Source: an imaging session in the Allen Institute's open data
# When the mouse goes still, inhibitory cells in visual cortex echo each picture

A picture appears for a quarter of a second and vanishes. While this mouse is shuffling its feet, the inhibitory neurons of its primary visual cortex answer with one smooth wave. When it holds still, the same neurons answer in three smaller beats, and the last comes about a third of a second after the screen has gone blank. Up to two thirds of the cells take part in this echo. It is largest in a small group near the cortical surface, cells that wake up as their neighbours quieten and that respond more to the echo than to the picture itself.

The session shows this well because the mouse, still in training, largely gave up its task two thirds of the way through the hour. The same 445 cells can be followed from restless work into idleness. The size and timing of their responses change a great deal, yet the picture can be read from them throughout.

## The circuit and the experiment

Cortical inhibitory neurons release GABA and fall into several families. Parvalbumin cells inhibit the bodies of excitatory neurons, somatostatin cells inhibit their dendrites, and VIP cells mainly inhibit other inhibitory cells. Layer 1, the outermost sheet, has its own residents, including neurogliaform cells, which spread slow inhibition over the dendritic tips where long-range inputs arrive.

In this four-month-old male, inhibitory neurons of all families were targeted with the fast calcium indicator jGCaMP8s, so any family name given to a cell below is a guess. A two-photon microscope sampled eight planes, each 9.5 times a second, from 35 to 300 µm deep. That spans roughly layer 1 to the bottom of layer 2/3. Activity is given as ΔF/F, the percentage change in a cell's fluorescence from its slowly moving baseline. The population began to respond within about 50 ms of image onset.

One of eight natural photographs flashed every 0.75 s, with grey in between. It repeated until another replaced it, and a prompt lick after the change earned water. Thirteen further changes came with a free drop, five at the start and eight after runs of misses. No flashes were omitted at this stage of training.

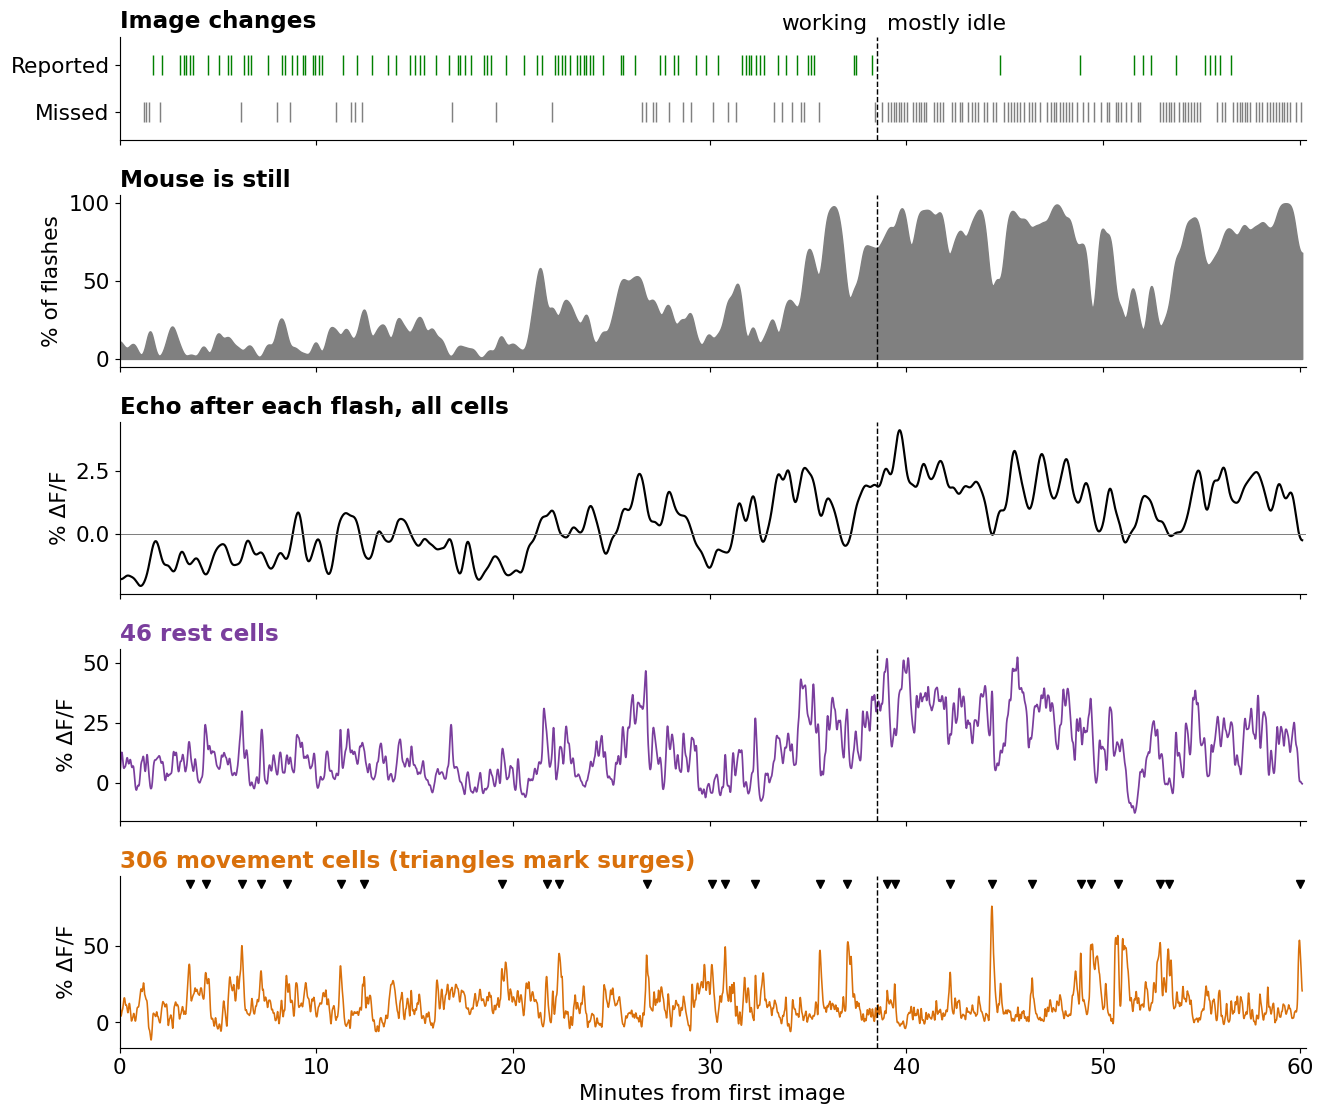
For the first 38.5 minutes, the working period, the mouse reported 85 of 116 changes (73%). It was impulsive, also licking on 20% of repeats that came after a pause in licking. In the remaining idle period it reported 11 of 114 changes (10%). It hardly ever ran: its wheel exceeded 5 cm/s for only 0.5% of the hour. "Moving" here therefore means fidgeting and small steps, above 0.8 cm/s, and "still" means below 0.2 cm/s. The mouse was still for 24% of flashes while working and 75% while idle. The lower three traces show the echo and two opposed groups of cells, described next.

## 1. In stillness the population answers in three beats

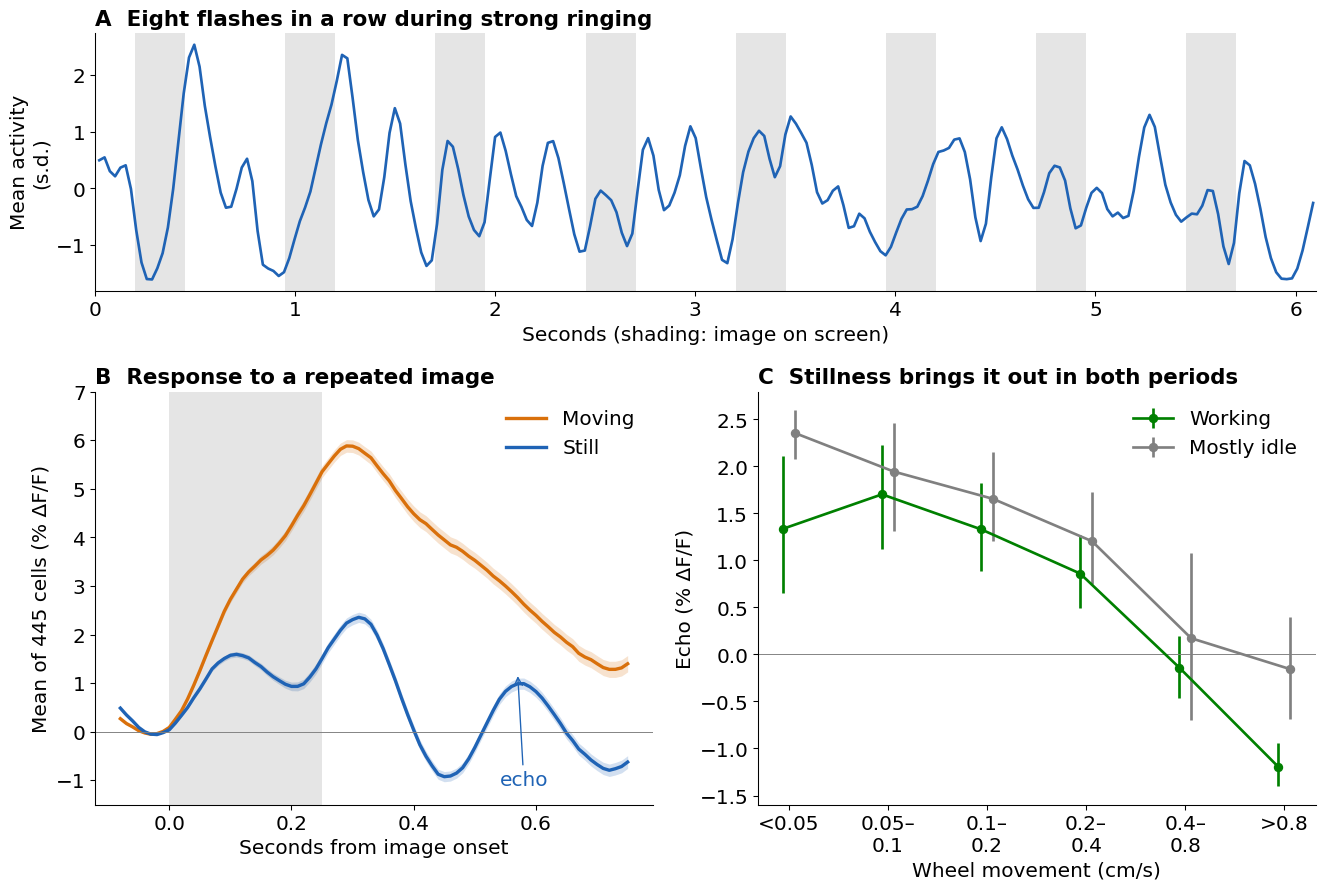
During stillness, mean activity peaks 0.11, 0.31 and 0.57 s after image onset (panel B). The first two peaks could simply mark the picture's arrival and departure. Nothing on the screen marks the third. Before it, activity drops below its starting level, reaching a trough near 0.46 s. The beats come about a quarter of a second apart, and in strong stretches they can be seen without averaging across flashes (panel A, a selected, filtered example).

The echo, measured as the rise from 0.46 to 0.57 s, averages 1.9% ΔF/F over 1,939 still flashes (95% interval 1.6 to 2.1). Over 1,297 moving flashes, activity instead falls by 1.1% in that interval, as the single wave decays. In stillness 293 cells (66%) have a reliable echo, against 33 during movement.

Stillness matters more than whether the mouse is doing the task (panel C). Still flashes give an echo of 1.5% in the working period and 2.2% in the idle period. Nor is the echo a product of slow drift in the recording. When the mouse became restless again around minutes 51 to 54, the echo fell from 2.1% to 0.5%, then recovered to 1.8%. Stillness is not the whole explanation, however. The brief pauses of the first 20 minutes produced little echo (0.4%). The cortex may also need a drop in arousal, which was not measured, or longer exposure to the pictures.

The echo is present at all eight depths. It also appears in the neuropil, the mesh of inhibitory axons and dendrites around the cells, but 190 cells keep it even when that surrounding signal is subtracted in full. Its size depends on the photograph, ranging from 0.8% to 3.7%, and the pattern across the eight photographs repeats between the two periods (correlation 0.89). Stray light from the screen cannot readily explain a signal that arrives during constant grey and depends on the animal's state.

Other work has described a 3–6 Hz rhythm in the visual cortex of immobile mice, a possible counterpart of the primate alpha rhythm (Senzai and colleagues, 2019). Visual stimuli can evoke such a rhythm (Einstein and colleagues, 2017), especially familiar ones (Gao and colleagues, 2021), and it has been tied to the loop between thalamus and cortex (Nestvogel and McCormick, 2022). The echo may be one cycle of that rhythm: a shared lull, followed by a rebound of thalamic input. The task may favour it by accident, since the picture lasts one cycle of a 4 Hz rhythm and repeats every three. This session cannot separate a true oscillation from a single delayed rebound after the picture ends.

The echo does not need the same picture to be repeated. On 69 changes seen in stillness, the bump above the decaying response was 1.7%, compared with 1.6% on the flash before, although the steeper decay left a net rise of only about 0.6%.

## 2. A superficial minority prefers rest and carries the largest echo

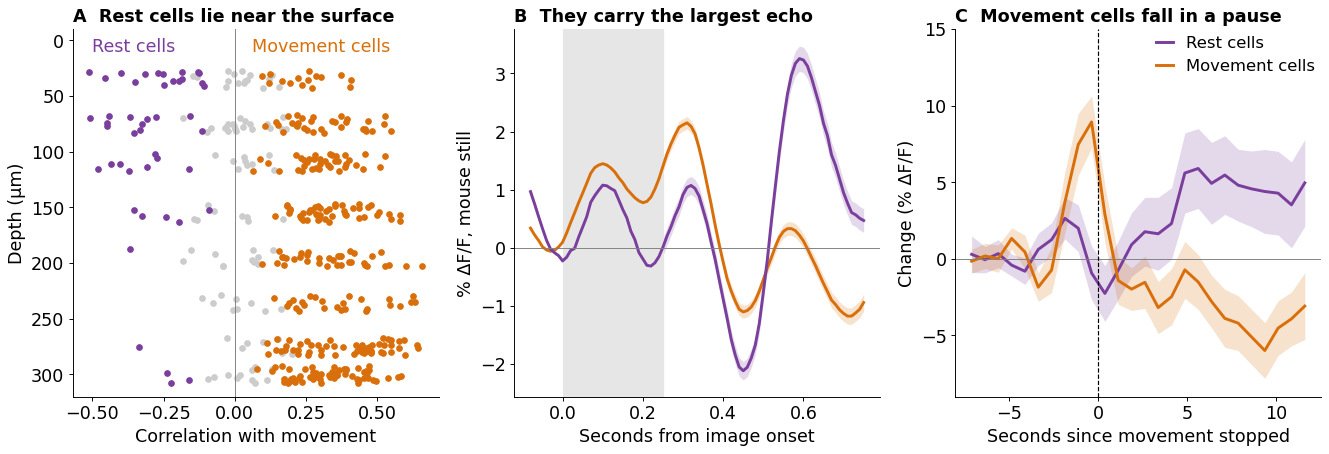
Most of these neurons are more active when the mouse stirs. Allowing for image identity and slow trends, 306 cells (69%) reliably rise and fall with wheel movement over spans of a few seconds. Call them movement cells. Another 46 (10%), the rest cells, do the opposite. The groups are the two ends of a continuous spread, but a cell's place in that spread is stable: preferences measured separately in the two periods correlate at 0.89.

Rest cells concentrate near the surface (panel A). They make up about a third of the cells at 35 µm and 21% of all cells down to 110 µm, but only 4% of those deeper. They are intermingled with movement cells in the same planes. Their preference is their own, since 43 of the 46 show it in uncorrected fluorescence while the neuropil around them leans slightly the other way.

In a still mouse, rest cells give two small beats to the picture and then a much larger third (panel B). Their median echo is 4.8%, against 1.5% in all other cells. Depth alone does not explain this, because their superficial neighbours reach only 1.4%. The contrast also holds when cells are chosen from the working period and tested in the idle period (4.9% against 1.9%).

Movement cells follow the body quickly (panel C). Across 28 pauses lasting at least 12 s, they rose with the last movement and then lost about 10% ΔF/F within a second or so. Rest cells tended to creep upward, but that rise was variable and unreliable in uncorrected fluorescence. Their clear swings take minutes. They averaged 10% ΔF/F during the working period and 31% in the first ten idle minutes, dropped to 6% in the restless spell, and then rose again to 19%. Movement cells mirrored the last three steps, going from 9% to 23% and back to 10%. The shallowest plane drifted about 13 µm in depth during the hour, but rest cells in the other planes show the same reversals.

Bugeon and colleagues (2022) identified inhibitory cells in this area by their genes. VIP cells and the family that includes neurogliaform cells were on average more active during running. However, one neurogliaform subtype and a layer 1 type of VIP cell fired more in stationary, oscillating states, as did parvalbumin basket cells and some somatostatin cells. Subtypes that prefer those states tend to express more inhibitory receptors for acetylcholine, a transmitter released during activity. Given their depth, a reasonable guess is that the rest cells include those neurogliaform and VIP exceptions and are released as acetylcholine falls. If they are neurogliaform, the dendritic tips of excitatory neurons would receive a pulse of slow inhibition shortly before each new picture.

Nothing here shows that rest cells generate the echo. Their activity and the echo in other cells rise and fall together over tens of seconds (correlation 0.70). Once movement, image and time are accounted for, however, their level on one flash says almost nothing about the echo on the next (0.02). Both probably follow a common change of state.

## 3. Stillness shrinks the response, but the picture can still be read

Repeated flashes excite 318 cells (71%), or about 170 if the neuropil is subtracted in full, and 334 (75%) distinguish among the photographs. State matters here too. The mean response peaks at 5.9% ΔF/F during movement but only 2.4% in stillness, and the number of cells that rise above their pre-flash level falls from 369 to 163.

Tuning is broad: the typical excited cell gives at least half its best response to four of the eight photographs. Single cells are also noisy witnesses. Image identity explains a median of only 6% of the variation in a cell's signal from flash to flash, about as much as movement and licking do (8%).

A more strongly visual set of 64 cells has over a fifth of its variation explained by the image. These make up 19% of cells below 110 µm and 7% of the more superficial ones, roughly the reverse of the rest cells' distribution. Only two cells belong to both groups.

Together the cells identify a repeated photograph on 99% of held-out flashes, where chance is one in eight. Accuracy is 99% whether the mouse is still or moving, working or idle, and it remains 99% on flashes with a large echo. Even twenty random cells do equally well in stillness and movement, at about 55%.

Part of this signal is carried over from earlier repeats, since activity in the grey gap before a flash already identifies the photograph 96% of the time. The rise caused by a single repeat identifies it less well, on 59% of still flashes and 70% of moving ones. On the first flash after a change, that rise points to the new image 81% of the time and to the old one only 2%. Lingering calcium could produce the carry-over, so it is not evidence of memory.

Broad tuning fits the established picture of inhibitory cells pooling input from many nearby excitatory neurons. The greater visual reliability at depth may reflect closeness to the input rising from layer 4, or the different mix of families below layer 1.

## 4. Suppressed cells are mostly shallow, and some may only seem suppressed

In 58 cells (13%), activity is lower during the picture than just before it, by a median of 1.6% ΔF/F. They make up 19% of cells down to 155 µm and 7% of those deeper. VIP cells are known to be suppressed by familiar images in this task (Garrett and colleagues, 2020), and some of these cells may be VIP cells.

Two observations call for caution. The suppression averages 2.7% in stillness but only 0.7% during movement, and 17 of the 58 are rest cells. A cell still coming down from the previous echo will look as if the next picture has inhibited it. Also, the neuropil brightens with every flash, so the result depends on how much of that glow is removed. Without any removal, 35 of the 58 dim on still flashes, but only eight dim across all flashes. In this session, a cell that is active in the grey gap need not be anticipating the next picture. It may be rebounding from the last.

## 5. Changes register even when the mouse ignores them

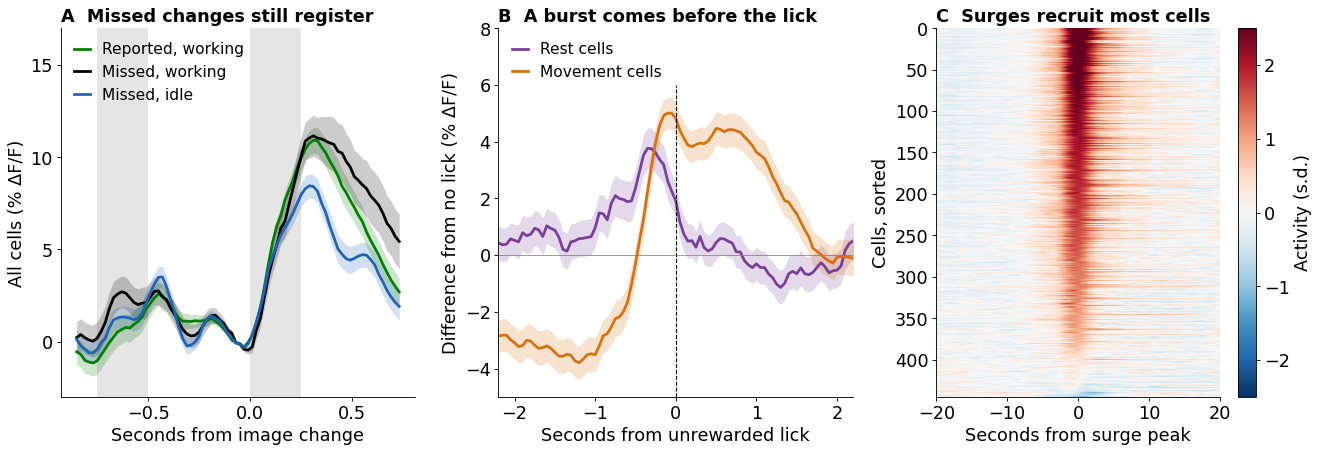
A new picture drives 323 cells (73%) more strongly than the repeat before it, and only two less strongly. On reported changes in the working period, the population response grows from 2.5% to 8.9% ΔF/F (panel A). The boost is gone by the next flash. The 31 missed changes in that period evoke almost the same response, 8.6%, but 18 of them drew a lick within 1.5 s and may have been noticed late. The idle period is the better test. Its 103 missed changes still evoke 7.1%, and those with neither movement nor licking evoke 6.4%.

The likely mechanism is adaptation. Inputs carrying the repeated picture weaken, and a new picture arrives through fresh ones. Because most of this signal survives when the mouse stops responding, the failure to act probably lies beyond these cells.

There is a hint that the state before a change matters. In the working period, the mouse reported 82% of changes preceded by the weakest third of echoes and 62% of those preceded by the strongest third. This link is fragile. It weakened once the photograph on the screen was taken into account, and it depended on how the echo was measured.

## 6. A burst precedes the lick, and comes with other movements too

The mouse's many mistaken licks show what the cells do before an action when the picture has not changed. Panel B compares 297 such licks with lick-free moments at the same point in the flash cycle and the same delay since the previous lick.

Movement cells are unusually quiet one to two seconds beforehand, when the mouse tends to pause. They then rise steeply, reaching half their climb 0.44 s before the tongue touches the spout and peaking about 0.1 s before. In all, 383 cells (86%) rise. The population gains 6.8% ΔF/F from that lull, about as much as a real image change adds, and ends about 4.5% above lick-free moments. Rest cells peak earlier, about 0.35 s before the lick, and are already falling when it happens.

This looks like a decision signal, but the wheel begins to move at least as early, reaching half its rise about 0.6 s before the lick. Moreover, 79 twitches of the wheel with no lick brought a burst as large as twitches with one (8.2% against 8.4%). The burst does persist before the 45 licks with almost no wheel motion (6.2%), so turning the wheel is not essential. It most likely reflects a general signal for the start of movement, carried by motor feedback or neuromodulators. Water adds little: one to three seconds after the lick, only 28 cells (6%) distinguish rewarded from unrewarded bouts.

## 7. The largest events are rare, slow and shared

The population's slow swells come in a continuous range of sizes. In the 27 largest, most cells surged together for about seven seconds (panel C). Mean activity reached a median of 35% ΔF/F, against a usual 11%, which far exceeds the response to a change. Across these events 392 cells (88%) rose and six fell. Even 27 of the 46 rest cells joined in, so the opposition between the two groups is not absolute.

At a typical peak, 36% of cells were simultaneously in the top twentieth of their own activity, and in the largest surge 81% were. Shifting the cells' records against one another in time never gave more than 11%. The ten seconds around each surge add up to 7% of the session, yet 64% of cells reached their highest sustained activity of the hour within them.

Surges occurred at similar rates in both periods, 16 while working and 11 while idle. Overall they were no more likely after a reward, although the largest peaked seven seconds after the idle mouse was given a free drop. They usually came with jiggling of the wheel, and the echo vanished during them. Yet most equally vigorous wheel movement brought no surge, and neither did the fastest walk of the session. They may be bursts of arousal that accompany grooming or shifts of posture. That is a guess, because no pupil or face measurements were available.

## What this adds up to

In this one mouse, the inhibitory network keeps reporting the picture and its changes while its own pattern of activity is reorganised. Slight movement favours the majority of cells and gives a large, smooth response. Stillness favours a mostly superficial minority and breaks a smaller response into beats. Whether training strengthened the echo cannot be learned from one session. The most direct next test is to read the genes of the rest cells and see whether they are the layer 1 types that their depth and behaviour suggest.

